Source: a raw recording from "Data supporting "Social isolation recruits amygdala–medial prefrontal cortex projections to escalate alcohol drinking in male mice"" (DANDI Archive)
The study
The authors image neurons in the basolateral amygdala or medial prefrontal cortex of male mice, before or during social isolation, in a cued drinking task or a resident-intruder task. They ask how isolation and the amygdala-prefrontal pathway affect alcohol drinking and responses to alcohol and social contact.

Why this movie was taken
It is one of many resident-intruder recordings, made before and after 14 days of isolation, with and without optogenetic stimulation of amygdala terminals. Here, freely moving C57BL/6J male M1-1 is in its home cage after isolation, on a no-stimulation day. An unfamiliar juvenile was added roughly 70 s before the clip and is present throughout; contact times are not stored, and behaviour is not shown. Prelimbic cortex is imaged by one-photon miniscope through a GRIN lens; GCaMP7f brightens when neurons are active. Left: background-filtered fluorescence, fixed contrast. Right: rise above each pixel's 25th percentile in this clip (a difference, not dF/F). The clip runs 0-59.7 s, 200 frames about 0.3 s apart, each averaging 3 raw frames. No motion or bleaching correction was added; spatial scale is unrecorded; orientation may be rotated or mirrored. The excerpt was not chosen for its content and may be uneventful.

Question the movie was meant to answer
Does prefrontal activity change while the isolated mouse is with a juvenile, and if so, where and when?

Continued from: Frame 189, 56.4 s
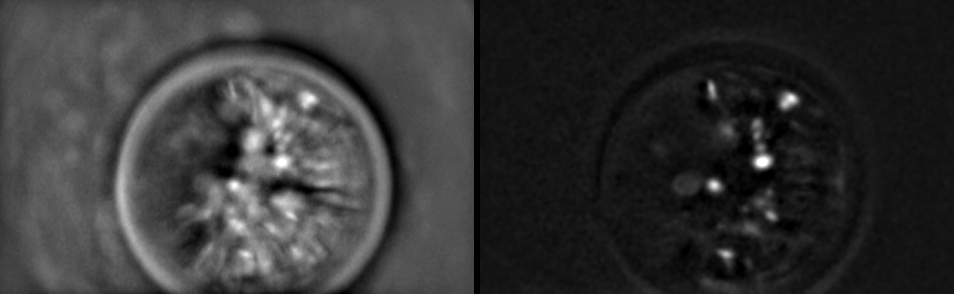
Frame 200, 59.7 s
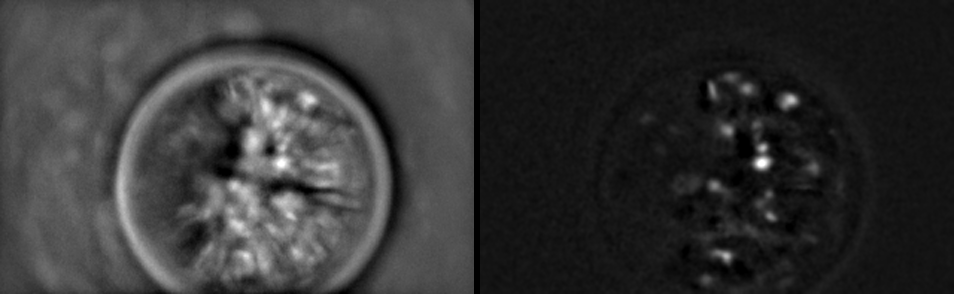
Prelimbic activity ends the clip as it began, sparse and locally changing. The soma at the vessel end of the chain stays at the display ceiling, consistent with continued firing. Just above it, a soma brightens from about 56.4-57.0 s, peaks around 58.2-58.5 s and then dims. It sits at the place of the soma that led at 0 s, offset by about a quarter of a cell width from the chain's third member, which had been fading there. So the clip's first leader has probably fired again, overlapping that chain member, while the upper chain members keep losing calcium.

The dim-side border soma loses calcium steadily from about 56 s, yet its oval companion barely changes until about 59.1 s. That weakens the scattered-light explanation and favours a separate, defocused source. Near the lower margin, a neuron that had brightened in the low fifties climbs to a strong peak near 58 s. Near the upper margin, two soft sources emerge by 57.6-58.2 s and persist while the rim is quiet, probably newly active deeper cells. Another near the far margin grows from 58.5 s, but vessel streaks leave movement possible.

Over the minute, small groups took turns without a sustained population-wide change; lacking contact times and a baseline, the juvenile's influence stays unresolved.

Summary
Prelimbic neurons combine recurrent excitation, local inhibition and long-range inputs; in slices, amygdala axons excite some prelimbic pyramidal cells and recruit feed-forward inhibition (PMC9803354). Spiking lets calcium in, and GCaMP7f reports it as a smoothed trace of recent firing. Over this minute with the juvenile, small groups of neurons took turns. A soma just above the central vessel led at 0 s, faded to about a third of the display ceiling by 6.3 s, and probably fired again at 57-58.5 s. Recruitment widened by 10.8 s, then shifted among three touching neurons, one of them at the ceiling from about 15 to 20 s. A burst came at 29.4 s, and a soma above the centre stayed at the ceiling from about 34.8 to 44.5 s. The densest run of new rises came at about 42.6-46.2 s. A chain of four neighbours rose in turn from about 49 to 54 s, its last member staying bright to 59.7 s. Near the upper margin, one neuron was prominent from 26 s and faded from about 36 s; two or three neighbours then took over from about 43 s. The dense pattern at 27.0 s was probably movement.

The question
The movie answers this partly. Activity does change during the encounter: the strongest sources differ at 0.0, 21.3, 35.4, 48.6 and 59.7 s. The changes are local, mostly around the vessel junction, among the upper cells, near the lower margin and along the dim-side border. I saw no sustained population-wide rise, although background filtering could hide a broad shared one, and the percentile subtraction could hide steadily active cells. Whether the juvenile or isolation causes any change is not answered. The juvenile is present throughout, and contact times, behaviour and a pre-contact baseline are missing. A one-minute clip of the same mouse with a juvenile before isolation shows similar sparse turnover (80 lasting rises against 92 here by the same criterion), so turnover itself is not peculiar to isolation, but one clip each cannot measure an effect. Similar turnover could accompany locomotion or ongoing network activity.

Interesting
1. Neighbouring sources became active in turn, most clearly along the chain (steps of 1.4-1.7 s). Local excitation, competition through inhibition or chance could do this. I am fairly confident of separate sources, not of coupling: close pairs of rises were only slightly commoner than when onset times were shuffled (32 against about 27), although a handful of truly linked pairs would escape that test. Extract cells after motion correction, compare lagged correlations with shuffled data across whole sessions, then photostimulate single cells.

2. Activity lasted very different times: one soma stayed at the ceiling for roughly ten seconds, while others took about two to five seconds to lose half their signal. Even the shorter decays are slow for GCaMP7f after a brief burst, so firing may taper, or buffering may stretch the signal. Different cell types or persistent states could explain the spread. The difference is clear, though display saturation complicates firing estimates. Combine unclipped traces with cell-type labels and calibrated spike recordings.

3. Fourteen lasting rises fell within 42.6-46.2 s, against five or six in a typical window of that length, including two distant neurons only 0.2 s apart. The brain was also displaced most around then, and across the clip new rises were commoner when displacement was larger. Movement or contact may therefore recruit cells, although displacement can also create false rises; in another prefrontal imaging study of mice, event rate outside interactions did not follow running speed (PMC9259602). Confidence is modest for one episode. Test whether such runs recur, align with scored contact or locomotion, and weaken when amygdala terminals are silenced. Several sources repeat: the border pair rose together near 9 and 47 s, and two spots beside the central vessel near 44 and 51 s, which is a better start for testing shared input than any single coincidence.

